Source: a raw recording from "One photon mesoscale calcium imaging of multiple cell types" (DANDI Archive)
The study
One-photon widefield imaging of the dorsal cortex of mice expressing GCaMP6 in excitatory neurons (imaged awake and anaesthetised) or in PV, SOM or VIP interneurons (awake).

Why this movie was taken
It is one recording of a collection made to compare cortex-wide activity across brain states and cell types; it was not chosen for its content and may be uneventful. Awake mouse SLC07, GCaMP6 in excitatory neurons; no stimulus or behaviour is recorded. Both hemispheres from above, front at the top; the picture may be mirrored. Left: 470 nm fluorescence, vessels dark. Right: 470 nm dF/F minus 395 nm (largely calcium-insensitive) dF/F, each against the pixel's median in this clip, -1.9% (black) to +3.6% (white); brighter is more calcium. Grey levels are therefore relative to this clip. Signals are pooled; single cells are not resolved. Each wavelength was taken at 10 Hz; 3 raw frames are averaged per frame (0.3 s), 200 frames, 0 to 59.7 s. Smoothed by 1.5 px; no motion or bleaching correction. Vessel-shaped changes and flicker outside the brain are residual blood or movement signals. Scale not reliably recorded.

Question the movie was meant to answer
How does pooled excitatory-neuron calcium vary over space and time across the dorsal cortex of an awake mouse?

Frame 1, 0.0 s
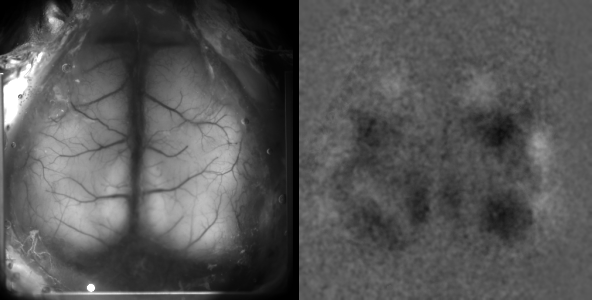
The dorsal cortex is a sheet of linked motor, somatosensory, visual and retrosplenial areas. Its excitatory neurons excite one another locally, across the callosum and through loops with the thalamus, while interneurons restrain them. When these cells fire, calcium enters through voltage-gated channels and GCaMP6 brightens, then fades over hundreds of milliseconds as calcium is cleared. Each pixel pools many cell bodies, dendrites and axons, so the signal reports population activity, blurred in time. In other awake mice, such activity follows arousal and movement and is often matched between hemispheres; with no stimulus here, the recording probes this spontaneous pattern.

At the start, the cortex is neither uniformly active nor silent. Calcium is below its clip median in paired patches: a mid-anterior lateral region, probably somatosensory; the posterior lateral cortex, probably visual; and a zone beside the posterior midline, probably retrosplenial. Frontal, probably motor, cortex is slightly above median on both sides. This rough mirror symmetry suggests shared callosal or thalamic drive, although the lateral dips are deeper in one hemisphere, whose lateral margin is also brighter. The dips are broad rather than vessel-shaped, favouring reduced neuronal activity over blood absorption, but one frame cannot separate active inhibition from a lull in input.

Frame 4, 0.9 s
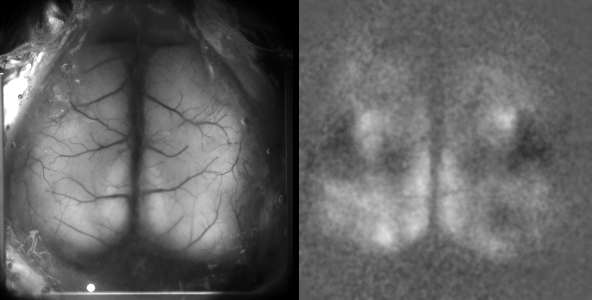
Excitatory activity moves through a succession of paired cortical areas within a second. Anterolateral cortex, probably motor and orofacial somatosensory, fires first: an arc brightens in both hemispheres at 0.3 s, more strongly on the side with the deeper dips, and has largely faded by 0.6 s. By 0.9 s, calcium around its lateral end is below median. Such a brief burst suggests firing stopped abruptly, perhaps through recruited inhibition or withdrawn input.

Probable retrosplenial cortex rises with the arc but stays active, its paired bands extending backward by 0.9 s. Because both start together, this is not simply one front-to-back wave; separate long-range or thalamic inputs could time each area. The mid-anterior somatosensory patches switch from dip to focal peak only at 0.9 s.

Probable visual cortex is least symmetrical: one side falls to its deepest trough at 0.6 s, then recovers towards median, while the other brightens, so shared drive is locally modified. A small movement could have triggered the sequence, but behaviour was not recorded.

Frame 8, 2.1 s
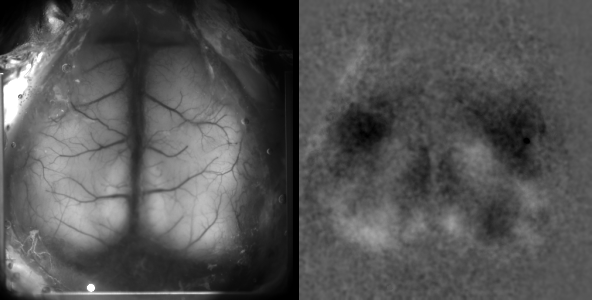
Excitatory activity keeps changing site, with paired areas peaking and falling silent in turn. The retrosplenial response fades from about 2% above median at 0.9 s to 1% at 1.2 s and near median by 1.5 s. By 2.1 s cortex beside the more anterior midline is below median on both sides while posterior retrosplenial cortex has risen again, so this strip does not act as one unit. Anterolateral, probably motor and orofacial, cortex stays modestly active at 1.5 to 1.8 s, mainly in one hemisphere, as a band bordered behind by falling calcium. At 1.8 s, a medial patch, probably hindlimb or trunk somatosensory cortex, brightens in each hemisphere; only one clearly persists at 2.1 s.

By then the anterolateral bands have collapsed and broad, deep troughs cover the somatosensory patches that peaked at 0.9 s. This peak-to-trough reversal fits recruited inhibition or loss of thalamic drive after a burst. Residual blood absorption could deepen the troughs, but their spread within 0.3 s seems fast for blood alone.

Probable visual cortex is above median on both sides at 1.5 s, then one side drops to a trough while the other stays active, supporting local modification of shared drive.

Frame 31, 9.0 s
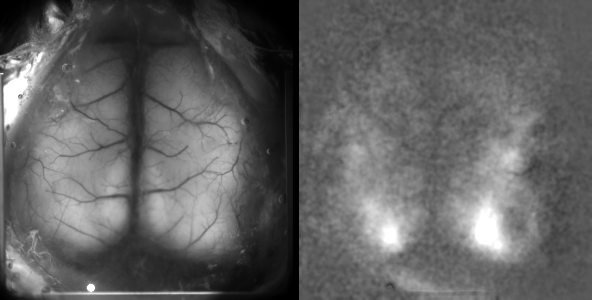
Excitatory activity concentrates in probable visual cortex of both hemispheres by 9.0 s, after anterior, medial and midline areas have taken turns. Anterolateral cortex, raised at 2.4 s, falls below median at 2.7 s just as a compact patch of probable limb or trunk somatosensory cortex fires on each side, 2.2 to 2.5% above median. The anterolateral suppression lasts to 3.9 s while medial and posterior cortex stays raised. Probable retrosplenial cortex drops to the display floor on both sides at 4.2 s and recovers within a frame; it is active at 6.3 s, then forms sharply bounded troughs from 6.6 s that persist on and off to 8.1 s, often beside raised lateral somatosensory cortex. Such confined silencing suggests selective inhibition or withdrawn input.

One hemisphere leads the visual burst. Its posterior patch and a more lateral, probably somatosensory, patch are raised at 7.8 s, while the opposite posterior cortex climbs little until both peak together at 9.0 s. The second side may have been recruited through callosal input, or by shared thalamic drive arriving unequally. The leading side was below median at 5.4 and 7.5 s, so release from suppression may have contributed.

Faint edge signals outside the brain hint at slight movement, but the brain itself does not shift, so displacement cannot explain such paired focal peaks.

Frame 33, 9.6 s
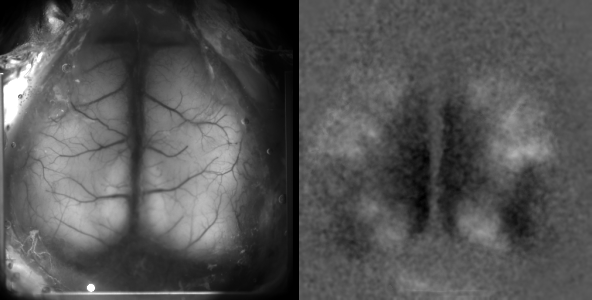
The visual burst is ending while excitatory activity falls along the midline. The paired, probably visual, patches are still strong at 9.3 s but only modestly above median at 9.6 s. This decay fits firing that has largely stopped, with GCaMP6 lagging as calcium is cleared.

Medial cortex falls below median before that burst has faded: shallow troughs at 9.3 s deepen by 9.6 s into long paired bands, from probable retrosplenial forward into medial motor and somatosensory cortex. This overlap argues against simple exhaustion of the visual burst. Shared thalamic withdrawal or recruited inhibition could silence both medial sides together. The sinus between the bands stays near median, so a uniform brightness drop cannot explain them.

Probable lateral somatosensory cortex looks raised on both sides, but its activity is uncertain: GCaMP6 fluorescence there is only 0.2 to 0.3% above median, and most of the apparent rise comes from a 0.7 to 1.2% fall in the 395 nm reference, as expected if blood rises after the burst and is over-subtracted. Behind it, posterolateral cortex drops within 0.3 s, far more deeply in the hemisphere with the larger visual patch, showing local control again.

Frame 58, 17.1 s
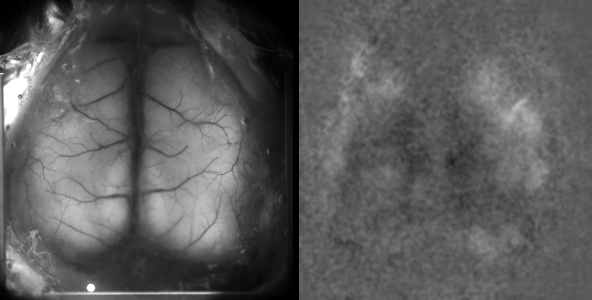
Posterior excitatory activity collapses twice after the visual burst, and probable retrosplenial cortex is the first area to reverse. Anterolateral cortex is active at 10.2 s, mainly in one hemisphere; by 10.5 s visual, retrosplenial and somatosensory cortex behind it are deeply low on both sides. Retrosplenial cortex becomes sharply bounded bright bands within another 0.3 s and is active again at 11.4 to 11.7 s. At 12.3 s visual and retrosplenial cortex fall to or near the display floor in both hemispheres. Fluorescence drops 1.8 to 2.9% while the 395 nm reference falls by 1% or less, so withdrawn thalamic drive or recruited inhibition explains these troughs better than blood alone.

Retrosplenial cortex returns weakly at 13.2 to 13.5 s and 14.7 to 15.3 s, then dips at 15.9 s as anterolateral, probably motor and orofacial, cortex brightens on both sides. This resembles competition, but at 14.7 s retrosplenial and lateral somatosensory cortex are raised together, so the opposition is not fixed.

Visual cortex on the side of the larger burst stays low to 15.3 s, but from 13.5 s its fluorescence is near median and the reference is raised, so lasting inhibition is uncertain. Somatosensory patches at 11.7 and 14.7 s are much stronger in that hemisphere, so local circuits or unequal inputs shape shared drive. By 17.1 s visual cortex is near median and weaker anterolateral activity persists; the vessel-shaped streak within it warns of some blood or movement signal.

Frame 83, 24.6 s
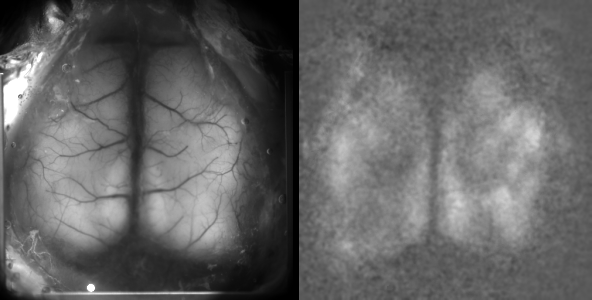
Excitatory activity swings from joint midline and anterolateral activity to deep posterior suppression, then to a widespread rise. Probable retrosplenial cortex is strongly active at 17.4 and 18.0 s while motor and orofacial cortex is active too, so these networks can fire together. By 18.3 s retrosplenial cortex has fallen by nearly 3% on both sides and visual cortex is low, while the anterolateral bands continue. The reference barely changes at the midline, so this fast fall is probably neuronal. Most areas are near median by 19.5 s. At 21.0 s a focal patch, probably whisker somatosensory cortex, stands out in one hemisphere only.

From 21.3 to 21.6 s visual, retrosplenial and somatosensory cortex are suppressed on both sides, and visual and retrosplenial troughs recur at 22.2 and 23.1 s. Neither a strong anterolateral burst nor a visual burst comes just before, so competition and after-burst exhaustion are not required; shared thalamic withdrawal or recruited inhibition fits better. A narrow strip between the troughs at 22.2 s is spared, suggesting separately controlled areas.

Retrosplenial cortex reverses first, bright by 23.4 s. Visual cortex follows in one hemisphere by 24.0 s, and by 24.6 s visual, somatosensory and frontal cortex are raised on both sides. Rebound or rising arousal could drive this spread, though vessel-shaped dark lines show that some blood signal remains.

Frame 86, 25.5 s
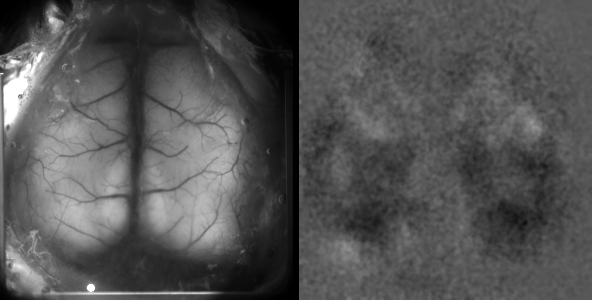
The widespread excitatory rise breaks into distinct paired areas, then gives way to suppression within 0.6 s. At 24.9 s calcium is concentrated in probable medial motor cortex, lateral somatosensory cortex and visual cortex of both hemispheres, with the lateral patch stronger on one side. Between them, a rounded zone of probable limb somatosensory cortex falls back on each side, slightly below median in one hemisphere and about to median in the other, while its neighbours are active. Such matched, local loss of activity fits recruited inhibition or area-specific withdrawal of thalamic input better than a global arousal change alone.

The activity is weaker everywhere by 25.2 s, with motor cortex slightly outlasting the posterior areas. By 25.5 s visual cortex is in a moderate trough on both sides, about 0.7% below median, and parietal and somatosensory cortex are low too, while probable retrosplenial cortex stays near median. Unlike the 22.2 s suppression, this one follows visual activity, so after-burst inhibition is plausible here. A streak along one lateral margin at 25.2 s suggests slight movement or blood signal, but would not produce the paired troughs.

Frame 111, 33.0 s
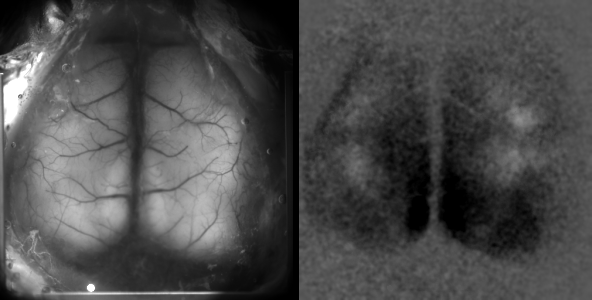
Excitatory activity swings between visual, anterolateral and somatosensory cortex, and the midline collapses three times. Probable visual cortex of one hemisphere rises at 27.3 s, its partner only by 28.2 s, when the partner gives the larger burst. By 28.8 s retrosplenial cortex has fallen to deep paired troughs; it is active again at 29.1 s. At 29.4 s anterolateral, probably motor and somatosensory, bands are active while rounded visual troughs form behind them, and by 29.7 s visual and retrosplenial cortex are deeply low together. By 30.6 s the lateral somatosensory ends of those bands are suppressed; by 31.5 to 31.8 s parietal, somatosensory and visual cortex are active in both hemispheres.

Retrosplenial cortex is already dipping then. By 33.0 s its troughs reach the display floor and extend forward into medial motor cortex, while visual cortex also falls, more deeply on one side. A lateral somatosensory patch stays active in that hemisphere; its partner is near median. Midline silencing is therefore a recurring state, through shared thalamic withdrawal or recruited inhibition. The reference is almost flat at the midline at 28.8 s, so the first collapse is hard to blame on blood; at 33.0 s a 0.5 to 0.8% fall shows that blood deepened the fluorescence loss.

The vessel-shaped lateral streak at 27.9 s suggests movement or blood signal.

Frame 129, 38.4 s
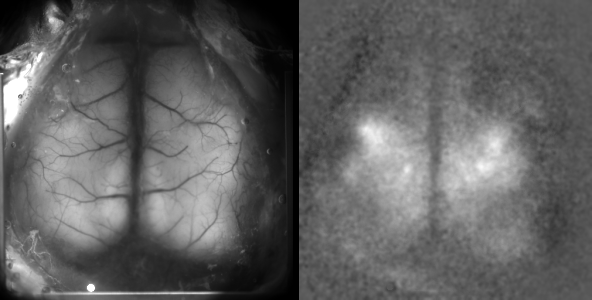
Excitatory activity sinks twice across nearly the whole dorsal cortex before probable limb and trunk somatosensory cortex fires strongly on both sides. The fall seen at 33.0 s spreads until almost every area is below median at 33.6 s. Retrosplenial cortex lifts by 33.9 s, and at 34.8 s medial motor and somatosensory cortex are raised in front of paired visual troughs, but suppression is again nearly global at 36.0 s, deepest along the midline. The reference changes little there, so a shared neuronal cause is likely: reduced arousal, thalamic withdrawal or recruited inhibition. Broad somatosensory troughs remain at 36.6 s with the midline near median.

Visual cortex in one hemisphere is low from 33.0 to 37.5 s. This outlasts GCaMP6 decay and suggests sustained inhibition or weak thalamic drive, but from 36.9 s its fluorescence is above median and only the raised reference makes the difference low.

Most cortex is near median at 37.5 s. Somatosensory cortex rises to about 0.9% at 37.8 s, stays raised at 38.1 s while retrosplenial cortex dips deeply, then reaches 2.3% on both sides at 38.4 s as retrosplenial cortex reverses. The two-step rise is not a simple immediate rebound; new thalamic input, perhaps with limb movement, could drive it. Anterolateral cortex stays near median, so limb territory can be recruited separately from its neighbours. The unbrightened sinus argues against a uniform artefact.

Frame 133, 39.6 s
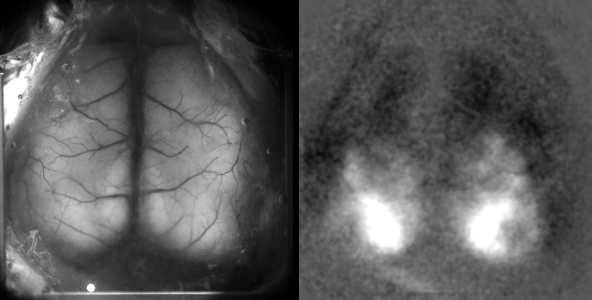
Excitatory activity passes from limb and trunk somatosensory cortex into probable visual cortex, which fires first in one hemisphere and then in both. By 38.7 s the leading visual area is already at the display limit, while its partner is only modestly raised. The partner stays weak at 39.0 s, rises at 39.3 s and peaks at 39.6 s. Callosal conduction takes only tens of milliseconds, so a lag of nearly a second suggests slower recruitment or separate thalamic drive rather than simple relay.

The leading area contracts toward a medial crescent as its partner peaks. Its fluorescence falls steadily from 3.7% above median at 38.7 s to 1.9% at 39.6 s, while a falling reference, as expected from blood arriving after the burst, keeps the corrected signal high. Firing there is therefore probably waning, although continued activity in the medial part is possible.

Probable retrosplenial cortex, raised at 38.7 s, falls to near median by 39.0 s. Frontal motor and lateral cortex drop below median on both sides by 39.6 s, consistent with recruited inhibition or withdrawn thalamic input as visual drive grows; part of that drop comes from a rise in the reference, so its depth is uncertain.

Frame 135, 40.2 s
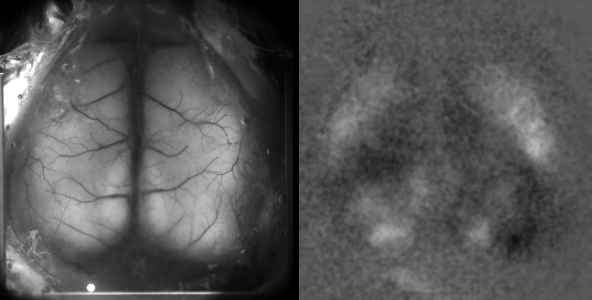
Excitatory activity passes from visual to anterolateral cortex, with the two overlapping. At 39.9 s probable visual cortex still reaches the display limit on both sides, but probable motor and orofacial somatosensory cortex has already climbed from its trough to about median. By 40.2 s it forms paired active bands, stronger in the hemisphere that led the visual burst. Withdrawn inhibition or a new thalamic drive, perhaps with a facial or body movement, could produce this switch; the faint persistent signal behind the brain is only weak support for movement.

Visual firing probably stopped abruptly, since only modest patches remain at 40.2 s. The leading side shrinks first, and its lateral visual cortex, which had already dropped out of the burst, falls into a focal trough. That order fits local after-burst inhibition, although delayed blood absorption could contribute. Somatosensory cortex behind the bands also falls below median, more broadly in the partner hemisphere, again suggesting neighbouring areas are separately controlled.

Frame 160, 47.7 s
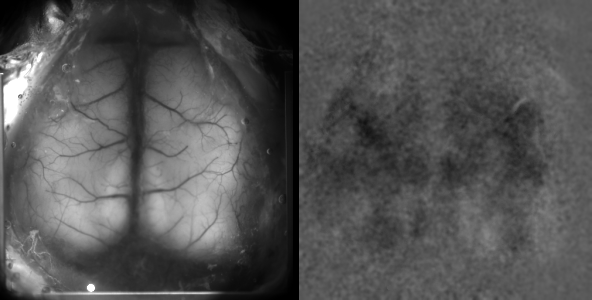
Excitatory activity moves from anterolateral cortex to the midline and then to a ring in visual cortex, before suppression spreads. The anterolateral bands peak at 40.5 to 40.8 s, more strongly in one hemisphere, and fade. At 41.4 to 42.0 s probable retrosplenial cortex is strongly active on both sides, peaking near 2.5% above median at 41.7 s, while the hemisphere that led the visual burst still has low lateral visual cortex. At 42.6 s that area sits inside a ring of raised calcium. Midline and visual cortex dip at 42.9 s, but the ring returns at 43.8 s with its centre below median. The centre may be part of primary visual cortex, still inhibited, with higher visual areas active around it.

At 45.0 s posterior cortex is raised and anterolateral cortex low; by 45.3 s this has reversed, with retrosplenial, visual and somatosensory cortex suppressed and anterolateral cortex near median. The spared front argues against a uniform loss of arousal, and the reference rises rather than falls at the midline, so blood does not explain the dimming. Retrosplenial cortex recovers by 45.6 s and visual cortex by 46.5 s, but somatosensory cortex in one hemisphere stays low. Lateral and anterolateral troughs are bilateral at 47.4 s and shallower by 47.7 s, so recovery is area-specific. A vessel-shaped streak from 45.3 s suggests some blood or movement signal.

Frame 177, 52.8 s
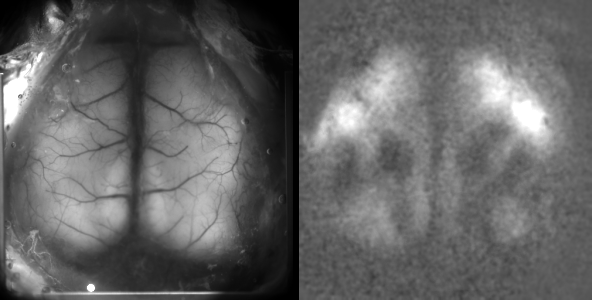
Probable motor and orofacial somatosensory cortex fires twice from deep suppression, and the second burst is the strongest anterolateral activity so far. Its paired troughs last through 49.5 s, then both bands burst at 50.1 s, 2 to 3% above median. By 50.7 s they are deeply low again and stay mostly suppressed until 52.2 s. At 52.8 s both bands are intensely active, about 3.5% above median, reaching the display limit laterally. Swings from trough to peak within 0.6 s fit released inhibition plus new thalamic or motor drive, perhaps with a facial movement, and are hard to explain by blood alone.

Limb somatosensory cortex is raised at 50.4 s as the first burst fades and at 51.3 to 51.9 s while orofacial cortex is low, then falls to about median as the second burst arrives. Neighbouring body-map territories may inhibit one another or receive alternating input, but both are low together at 48.0 s, so opposition is not strict.

Visual cortex is raised at 49.5 s, again as a ring in one hemisphere. No visual burst comes just before, so the spared centre need not reflect after-burst inhibition; the contrast is present in the fluorescence itself while the reference is even, so blood does not create it. Retrosplenial cortex is modestly raised alongside the later anterolateral burst, against fixed midline-lateral competition.

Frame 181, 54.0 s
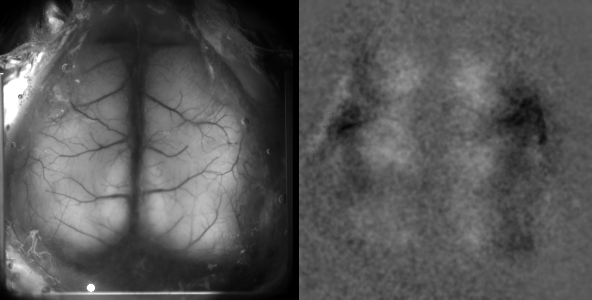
The anterolateral burst ends from its lateral end inward while suppression passes through the cortex behind it. Probable motor and orofacial somatosensory bands stay active but fade through 53.4 s; by 53.7 s only medial frontal motor patches remain. At 53.1 s somatosensory troughs deepen just behind the bands, and by 53.4 s probable retrosplenial cortex is about 0.9% below median on both sides, the sinus spared. Its fall just after the burst's peak could reflect recruited inhibition or thalamic withdrawal, though one such sequence does not establish competition between midline and lateral networks.

The posterior trough is brief: retrosplenial cortex recovers by 53.7 s as probable visual cortex and small lateral patches, perhaps higher somatosensory or auditory cortex, rise on both sides.

At 54.0 s the body map has reversed: limb somatosensory cortex, low at 53.7 s, is modestly raised and orofacial cortex is low. After-burst inhibition fits, but blood has clearly changed here: on one side orofacial fluorescence is nearly 5% below median and the 395 nm reference more than 3% below, so only about 1.4% remains after correction and its exact depth is uncertain.

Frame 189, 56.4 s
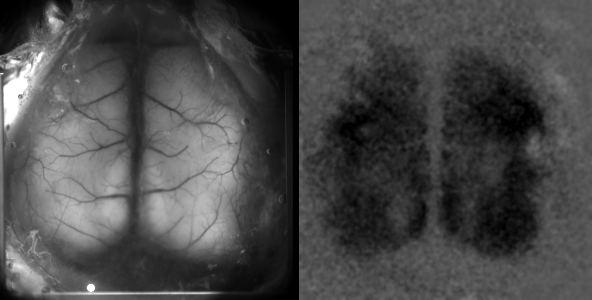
Excitatory activity falls across nearly the whole dorsal cortex, directly after a strong posterior rise. Probable visual and parietal patches are active on both sides at 54.3 s. At 54.6 s anterolateral cortex drops to the display floor in places and retrosplenial cortex dips with it; retrosplenial bands then return at 54.9 s, and mainly one visual area is active at 55.5 s. At 55.8 s retrosplenial, parietal, limb somatosensory and visual cortex rise together in both hemispheres. Throughout, anterolateral cortex stays below median, longer than GCaMP6 decay alone would explain, suggesting sustained inhibition or weak thalamic drive, perhaps deepened by blood.

By 56.1 s retrosplenial cortex has swung from 1.2% above median to 1.8% below within 0.3 s, beside equally deep anterolateral troughs, with parietal cortex between them near median, so these networks can be silenced jointly rather than only compete. Within another 0.3 s motor, somatosensory and visual cortex have dropped too, while the retrosplenial troughs are already shallower. Area-specific silencing has thus widened into a shared down-swing, as at 33.6 and 36.0 s, probably through thalamic withdrawal or falling arousal. The reference is near or slightly above median at the midline, so neurons rather than blood drive the fall; the near-median sinus also excludes uniform dimming.

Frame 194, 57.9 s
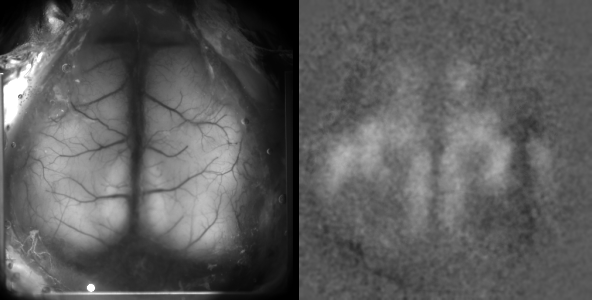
Excitatory cortex recovers from the shared down-swing area by area. At 56.7 s motor and orofacial troughs reach the display floor on both sides. Probable retrosplenial cortex deepens again in one hemisphere and stays deeply low in the other, so its easing at 56.4 s was not the start of recovery.

By 57.0 s frontal cortex is back near median, and at 57.3 s retrosplenial cortex becomes active in paired bands. Somatosensory cortex stays low through 57.6 s, while retrosplenial activity shrinks to two posterior patches. This staggered order argues against a single arousal-driven return and suggests separately timed thalamic input or release from inhibition.

By 57.9 s somatosensory cortex has switched from trough to raised activity in both hemispheres, with medial bands extending again behind it. In one hemisphere the activity curves around a near-median zone, probably trunk or parietal cortex that was not recruited. The 0.3 s switch favours renewed firing over blood clearance, although the dark vessel-shaped lateral streak shows residual blood or movement signal. Visual cortex remains near median.

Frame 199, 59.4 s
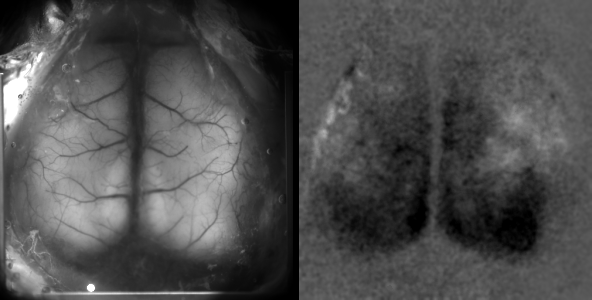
Excitatory activity builds into a bilateral somatosensory burst, becomes one-sided, then collapses across posterior cortex. At 58.2 s probable limb and trunk cortex fires on both sides while anterolateral motor and orofacial cortex is low; by the burst's peak orofacial cortex is near median, so the two are not strictly opposed. By 58.5 s the burst reaches the display limit in one hemisphere and fills the zone spared at 57.9 s, so that zone was recruited late rather than excluded. Its partner fades by 58.8 s, its fluorescence already near median, as the leading side spreads back into parietal and medial visual cortex, suggesting unequal local recurrence or thalamic drive.

Probable retrosplenial troughs appear at the burst's height, deeper on the side that fades first. By 59.1 s most activity has gone, and by 59.4 s visual and retrosplenial cortex are deeply low bilaterally, with only lateral somatosensory activity left, mainly on the leading side. Recruited inhibition or thalamic withdrawal fits the rapid posterior fall, where the reference changes little. In limb cortex a large blood response follows the burst: the reference is about 3% below median by 59.4 s. Edge signals from 58.5 s suggest movement, a possible source of the limb drive.

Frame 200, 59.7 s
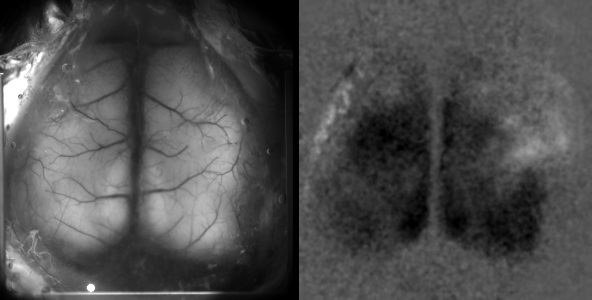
The suppression now reaches forward into the body map, while part of visual cortex begins to recover. Probable limb and trunk somatosensory cortex, which fired at 58.2 s, is below median on both sides, apparently more deeply in the partner hemisphere that faded first. That asymmetry is not secure: GCaMP6 fluorescence is almost equally low on the two sides, about 4% below median, and the difference arises because the 395 nm reference has fallen further on the leading side. A large blood response after the burst therefore accounts for much of the dimming, and how firmly each side is silenced, through inhibition or withdrawn thalamic input, cannot be ranked.

Probable visual cortex eases towards median in the partner but stays deeply low laterally on the leading side, and posterior retrosplenial troughs persist in both. The reference changes less in these posterior areas, so their suppression is more clearly neuronal. A compact lateral somatosensory patch, perhaps whisker or secondary cortex, remains active only on the leading side, with fluorescence about 1% above median, so this area escapes the shared down-swing. The clip ends before recovery can be followed.

